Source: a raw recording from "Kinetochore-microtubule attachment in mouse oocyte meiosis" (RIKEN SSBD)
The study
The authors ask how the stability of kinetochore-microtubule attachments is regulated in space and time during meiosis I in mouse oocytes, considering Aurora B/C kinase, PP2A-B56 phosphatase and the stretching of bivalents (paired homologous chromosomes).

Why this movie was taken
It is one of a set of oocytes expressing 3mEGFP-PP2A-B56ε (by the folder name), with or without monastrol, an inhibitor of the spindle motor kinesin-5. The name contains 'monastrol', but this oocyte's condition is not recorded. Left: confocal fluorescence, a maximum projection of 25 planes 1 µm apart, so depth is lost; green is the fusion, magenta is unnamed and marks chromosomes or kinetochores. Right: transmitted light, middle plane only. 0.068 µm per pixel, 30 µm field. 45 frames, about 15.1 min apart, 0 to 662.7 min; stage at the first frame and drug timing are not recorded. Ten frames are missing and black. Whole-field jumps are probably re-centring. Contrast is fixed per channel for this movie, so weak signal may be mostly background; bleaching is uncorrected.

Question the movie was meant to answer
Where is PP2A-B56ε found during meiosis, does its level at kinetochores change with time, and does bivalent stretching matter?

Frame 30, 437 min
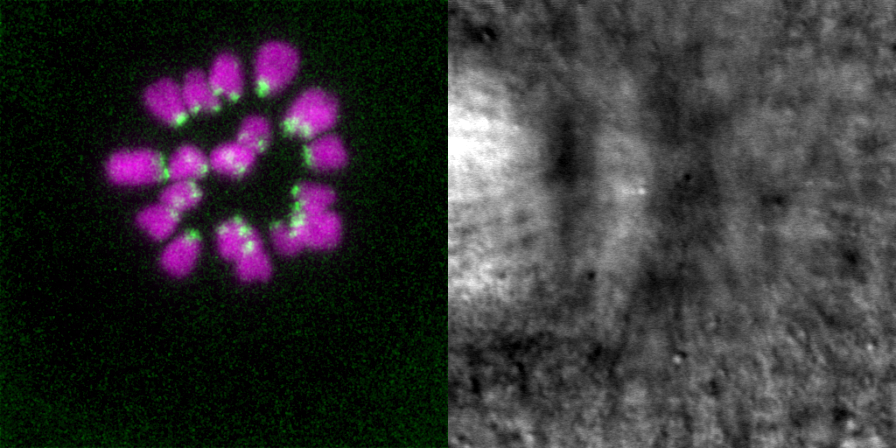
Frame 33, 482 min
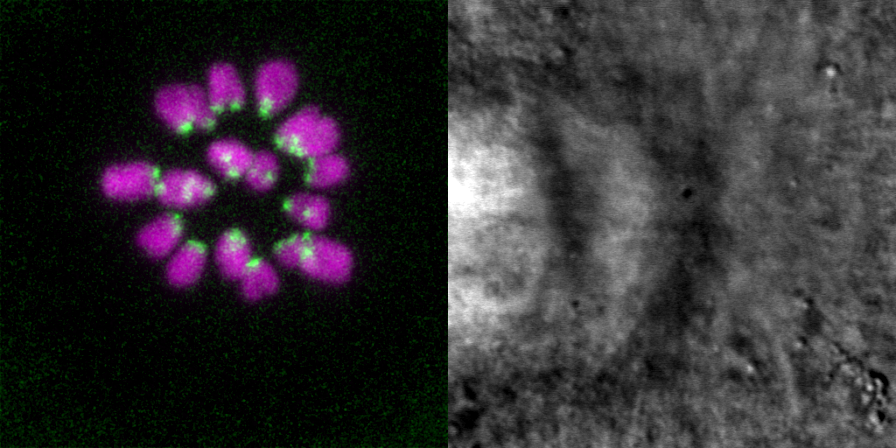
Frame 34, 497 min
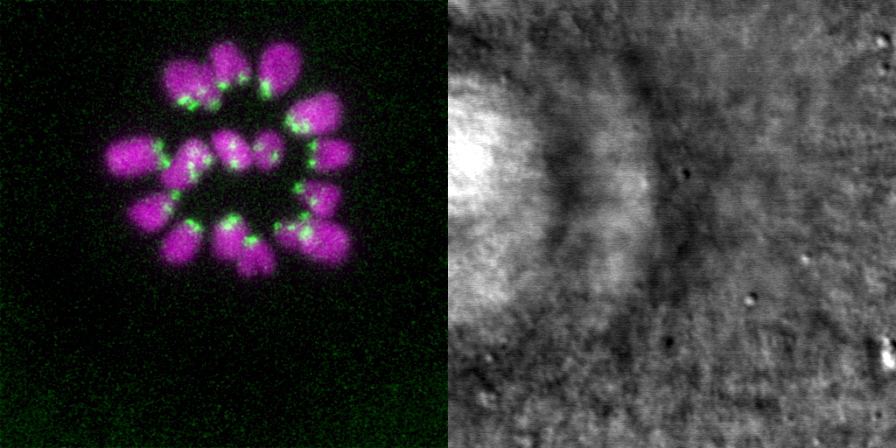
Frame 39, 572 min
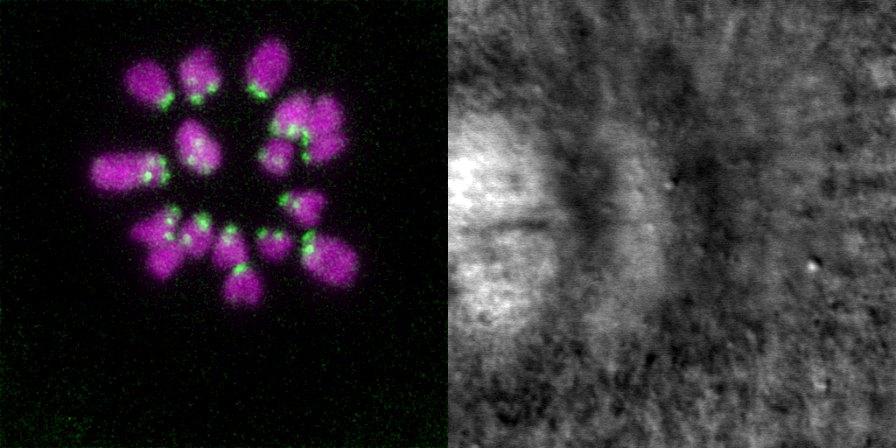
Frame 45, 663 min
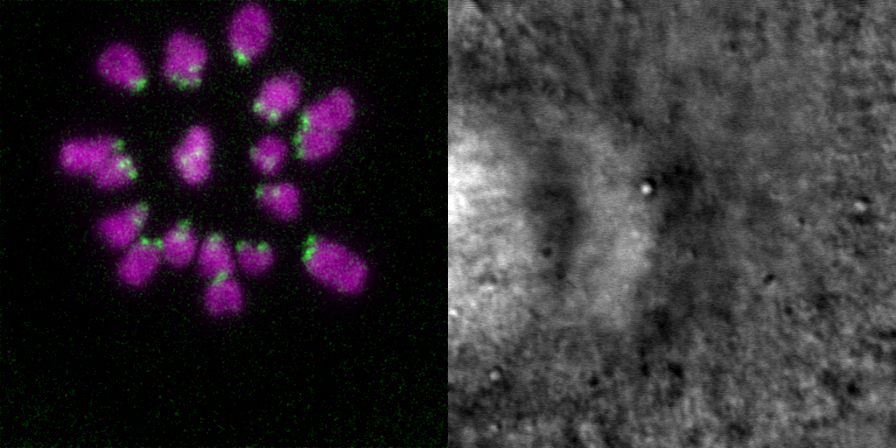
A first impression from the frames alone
The rosette contracts early, holds for hours, then expands with kinetochores still facing inward. Seen in frames: the group shrinks from about 19 to 16-17 µm by 196-256 min, holds near that size for over four hours, then widens to about 18 µm by 572 min and 21 µm by 663 min. The foci move outward too (about 4.5, 5.3, then 6 µm from the centre), so the arms are not merely splaying. Inference: attachments first pull kinetochores in, then the balance shifts to outward force from longer kinetochore microtubules, stronger chromokinesin pushing, or a growing or fragmenting pole. Late widening also occurs in another rosette-forming oocyte of the set, which makes a one-cell accident less likely. Flattening in depth remains an alternative because this is a projection.

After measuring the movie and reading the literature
Late widening of a one-centred chromosome shell
In both of the two mouse egg cells (of four examined) whose chromosomes stayed arranged around a single centre, the chromosome group as seen in a flattened image widened by about a quarter to a third late in the recording, with the microtubule-attachment sites moving out but mostly still facing inward; why is unknown.

Not shown here: the true 3D size, any microtubule or pole behaviour, and the drug condition. The movies are maximum projections without a spindle label, so what follows concerns projected positions; mechanism is untested.

In this oocyte chromosomes settle after nuclear breakdown into a hollow rosette with PP2A-B56ε foci on the inner faces, the layout expected when kinesin-5 is blocked (established knowledge). The group narrows from a mean diameter of 19.0 µm at 136 min to 16.0 µm at 301-346 min, then widens to 18.5 at 572 and 21.4 µm at 663 min. Chromatin area stays at 111-124 µm² from 256 min, and three thresholds agree. The middle phase creeps up at 0.17 µm/h; near 500 min the rate becomes about 1.5 µm/h.

The kinetochore side moves too: bright foci go from about 4.6 to about 6.2 µm from the centre, whether 20, 30 or 36 are used (5.9-6.3 late). They stay inward: 84-100% of peripheral foci, against about 50% for random chromatin pixels. The spread is not one stray bivalent, but it is uneven, and a few tracked bodies moved slightly inward.

L17, the only other persistent rosette, widens from 18.1 to 23.0 µm, from about 375 min, with foci moving from 5.2 to 7.7 µm and 74-96% inward. So late widening is 2 of 2 rosettes. Early contraction is 1 of 2, and foci were never seen to be drawn in, so the proposed early pull fails.

One result goes against treating the widening as special. L6 and L8, which form a plate or divide, widen early to 22.7 and 22.9 µm and later shrink to about 16 µm. The final rosette width is therefore ordinary; its late timing is what differs, and it may be a delayed form of usual spreading.

Projection could have produced part of it. Tilt is unlikely because both axes widen, and a round shell must have spread sideways to show these distances. But flattening to about 0.6 of the depth at constant volume would look the same. Growth of the spindle, outward pushing, a loosening pole and decline after long imaging also remain; I favour growth or pushing at about 45%.

The record's abstract does not mention rosette size, and the paper was not available. The nearest paper opened, PMC12457643, plots microtubule volume over time in monastrol-treated mouse oocytes; that plot, which I could not see, may already contain this growth. I found no report of late outward movement of the kinetochore shell in ten searches. With two cells and no 3D data, this is a modest lead.

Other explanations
(1) Lateral spread with flattening in depth at constant volume: about 25%. Not testable in a projection; a hull rise of 1.7x would need depth about 0.6x. A shell of constant 3D radius alone cannot explain it, since a projected separation never exceeds the true one: a round 16-µm shell cannot show 20-21 µm without spreading sideways. (2) Tilt of a shell already long in depth: about 5%; minimum Feret also rises, 15.1 -> 19.7 µm (main) and 16.4 -> 20.5 µm (L17). (3) Pole loosening or fragmentation, or late partial bipolarization as drug wears off: about 15%; the spread is uneven (1.35 v 1.16; 1.39 v 1.19), but no two-pole arrangement appears. (4) Decline or light damage after many hours: about 10% as main cause; signal dims, no unexposed control. (5) Delayed ordinary prometaphase spreading: overlaps with the best explanation; supported by the widths in L6 and L8. Rejected: one escaping bivalent (leave-one-out); blur or threshold drift; random foci selection. Anaphase unlikely: steady chromatin area, closed ring bivalents still present in L17.

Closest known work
Nearest: PMC12457643 (opened), live imaging of mouse oocytes with monastrol; Fig. EV3D-G plots spindle aspect ratio and 3D volume over time, and the text says the microtubule mass is not significantly reduced at 2 h after envelope breakdown. Same: organism, drug, spindle size over time. Differs: microtubule volume, not kinetochore position. Left as possibly new: late outward movement of the inward-facing kinetochore shell; but I could not see the volume plot, which may already show the growth. PMC7253481 (opened): monastrol blocks bipolarization in mouse oocytes; no late widening in passages read. PMC4742958 (opened): Kid/NuSAP outward force in monastrol-treated HeLa cells; a candidate mechanism, over minutes. PMC7363986 (opened): only cites the source. PMC3898714 (opened): no match for the terms.

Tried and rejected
Unlimited foci detection: counts rose to about 200 as chromatin noise crossed the threshold, giving a false radius of about 8 µm; replaced by a fixed number of brightest foci. Watershed identities are imperfect (14-18 objects in most rosette frames of main; up to 29 in L17), so single-bivalent displacements are not relied on and the tracks are a subset. Frames 10-21 kept only 6 tracks. Transmitted light shows faint radial texture and a droplet, but no measurable pole. Axial flattening could not be tested from projections.

